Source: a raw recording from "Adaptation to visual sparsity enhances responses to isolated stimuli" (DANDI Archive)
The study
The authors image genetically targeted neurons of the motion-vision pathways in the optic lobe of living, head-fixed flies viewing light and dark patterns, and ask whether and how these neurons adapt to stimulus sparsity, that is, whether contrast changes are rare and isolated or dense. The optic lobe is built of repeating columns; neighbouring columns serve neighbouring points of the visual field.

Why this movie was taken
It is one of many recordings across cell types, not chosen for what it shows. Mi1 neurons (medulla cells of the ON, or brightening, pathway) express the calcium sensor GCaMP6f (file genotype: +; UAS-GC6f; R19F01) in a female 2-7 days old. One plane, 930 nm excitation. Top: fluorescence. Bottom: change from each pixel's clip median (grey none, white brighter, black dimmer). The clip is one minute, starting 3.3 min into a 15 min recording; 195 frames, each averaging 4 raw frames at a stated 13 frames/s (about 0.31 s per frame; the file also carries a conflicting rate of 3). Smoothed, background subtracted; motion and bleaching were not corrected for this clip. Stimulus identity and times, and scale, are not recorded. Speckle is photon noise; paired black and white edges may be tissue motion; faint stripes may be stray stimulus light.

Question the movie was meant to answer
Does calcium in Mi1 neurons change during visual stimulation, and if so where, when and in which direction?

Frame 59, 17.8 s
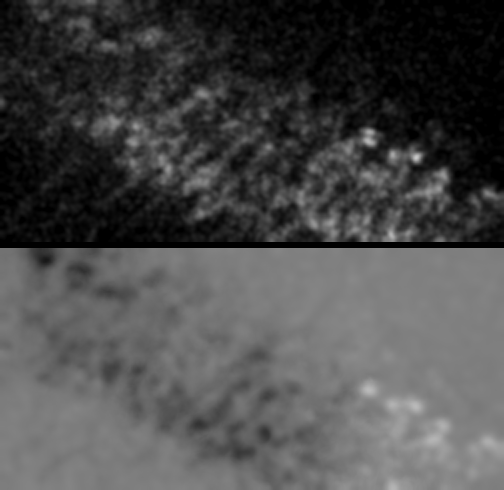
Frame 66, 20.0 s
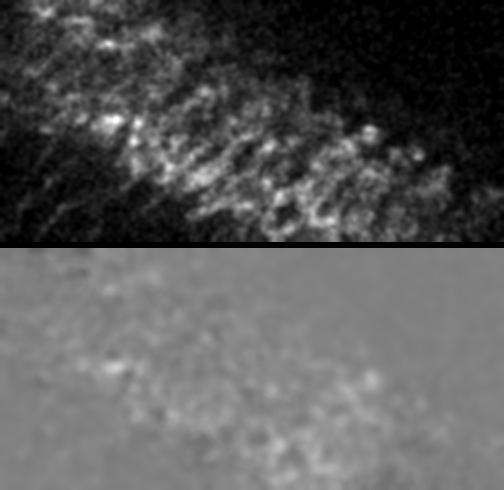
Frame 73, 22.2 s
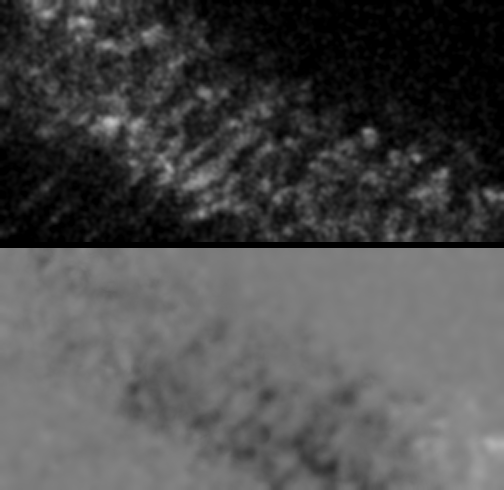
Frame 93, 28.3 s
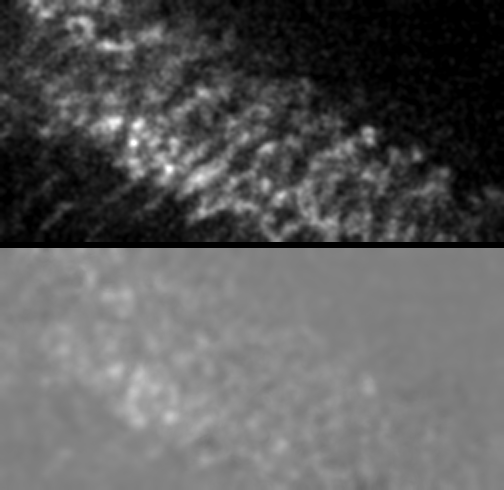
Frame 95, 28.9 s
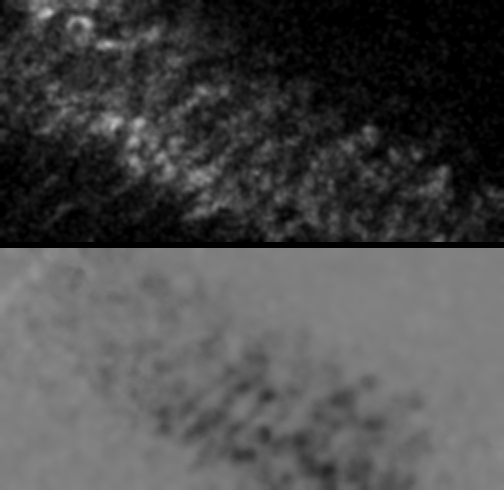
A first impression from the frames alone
Column-to-column activation reverses direction after the second shared low. Seen in frames: from 16.6 to 32 s the swelling-lined end rises and falls first and the ringed end last (clear at 17.8-18.5 s and 30.5-30.8 s). From about 35.7 s the ringed end leads, for example troughs at 37.5-38.5 s and a rise at 50.5-51.1 s. Half the band is crossed in roughly 0.35-0.4 s both ways. Established knowledge: neighbouring columns view neighbouring points, so a moving pattern should give this. Inference: a pattern reversed its motion. Intrinsic or lateral propagation would not readily reverse at the same speed. Sampling at 0.31 s could mislead for any single fast pass, but slow fluctuations show the same order.

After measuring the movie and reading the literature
Activity sweep across fly visual columns reverses direction
In this one recording, brightness changes sweep across a row of fly visual neurons in about two thirds of a second, first one way and then, about 35 seconds into the clip, the other way at almost the same speed, most likely because the pattern shown to the fly reversed its motion, although no record of the pattern was available to prove it.

The decisive test, matching this movie to a stimulus log, cannot be run because the files carry none. What is seen is a reversal of travel in one recording; its cause is inferred.

Mi1 neurons repeat once per column, so a row of them should report a moving pattern as a travelling calcium change. I compared timing in 16 bins along the band. The lower-right end leads in 14 of 14 non-overlapping windows centred before 35 s, and the upper-left end in 10 of 10 after 36 s. Whole-band delays are -0.66, -0.68 and +0.61 s in the three periods, beyond random-direction surrogates. Two independent halves of the band agree. The switch falls near 35-36 s, close to a step up in mean fluorescence. The earlier direction also holds in the first 16 s, which the first reader did not claim. A few single transitions show no clear order, including the rises near 34.5 and 38.8 s, and the 48-60 s portion alone narrowly misses the strictest surrogate criterion.

Could processing have made it? Averaging four frames leaves simulated broadband waves with the right sign and size, and simultaneous signals at zero; a fast periodic wave can come out reversed. The data are broadband, with one sign at 11 of 11 frequencies in each period and the opposite sign in the last, so aliasing is unlikely. Tissue shifts are small, and the modulation scales with GCaMP signal instead of adding to dark tissue. The clip is a one-minute excerpt, so other reversals in the recording are unknown.

No other movie opened (0 of 4) shows sustained drift with one reversal. Related evidence comes from 3 of 4: isolated sweeps at shared recording times. In the two Mi1 movies 14 of 14 sweeps from 20 s alternate in tilt, 12 beyond two standard errors; earlier ones do not alternate cleanly. In the Tm3 movie 3 of 6 events are clear, with both signs. Shared timing across animals points to the stimulus. The T4/T5 movie was uninformative.

A drifting, non-periodic pattern that reversed, followed retinotopically, is the best explanation (about 90%). Eye movement, intrinsic waves, aliasing and imaging artefacts share the rest.

The record concerns sparsity and polarity, not travel direction; the paper was not found, so its Methods were not checked. The nearest paper opened, PMC13211874, images Mi1 and states retinotopic input to the medulla. I found no printed plot of this reversal, but it follows from retinotopy and an opposing stimulus. The observation is sound and ordinary, so interest is low; it could help recover stimulus epochs from files without a log.

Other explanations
1. Temporal aliasing of a fast periodic pattern: about 2%. For: a simulated 2 Hz periodic wave, averaged by 4 frames, does return the wrong sign (-1.02 s for a true +0.65 s). Against: simulated broadband waves return the right sign and near-right size (3 of 3 at each of four delays), and the data are broadband with one sign at 11 of 11 frequencies per period.
2. Intrinsic or lateral propagation: about 3%. For: no stimulus log; state (mean calcium) changed near the switch. Against: near-equal speed both ways; opposite sweeps at shared recording times in other flies; no consistent order between sweeps. Not directly excluded in the main movie.
3. Tissue motion, scan timing or stray light: about 1%. Against; scan delay within a 0.077 s raw frame cannot make 0.65 s or flip sign (inference).
4. Eye or head movement over a stationary pattern: about 4%. Against: one steady delay for over 30 s, then another for over 20 s, implies constant drift (inference); eye position was not recorded.

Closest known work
Nearest opened: PMC13211874 (passages). Images Mi1 with GCaMP6f, states that lamina cells carry signals retinotopically to the medulla, and shows C2/C3 responding to ON edges in eight directions without direction preference. Same: cell type, indicator, retinotopic input, moving stimuli. Differs: no position-time lag across Mi1 columns or reversal in the passages read. What is left as new is only the description of this reversal in this recording, not a principle.
PMC11450186 (passages opened): gratings in two opposing horizontal directions for T4/T5 and one for other neurons. Differs: luminance gain is the question; no column order in passages read.
PMC6884396 (passages opened): rigidly translating natural scenes, behaviour and models. Differs: no Mi1 imaging in passages read.
PMC4978522 (abstract only): stimulates single columns in sequence and records T4. Differs: T4, not Mi1 population order.

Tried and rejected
Centroid timing of isolated sweeps is noisy: in the other movies several tilts lie within 2 standard errors of zero. Half-crossing timing failed for the multi-peaked rise at 16-18.5 s and gave no order near 34.5 and 38.8 s. A two-dimensional plane fit agreed in sign and size with the axis fit (x-slowness -0.0016, -0.0016, +0.0018 s per px). Beamforming between sweeps in other Mi1 movies gave low power and no consistent direction; simulated simultaneous signals return 0.00 s (3 of 3), so the method does not make order by itself. T4/T5 fits were pinned at the search limit. Averaging: 4-frame means of simulated broadband waves keep sign and size; fast periodic waves can flip sign, and were tested for by frequency.

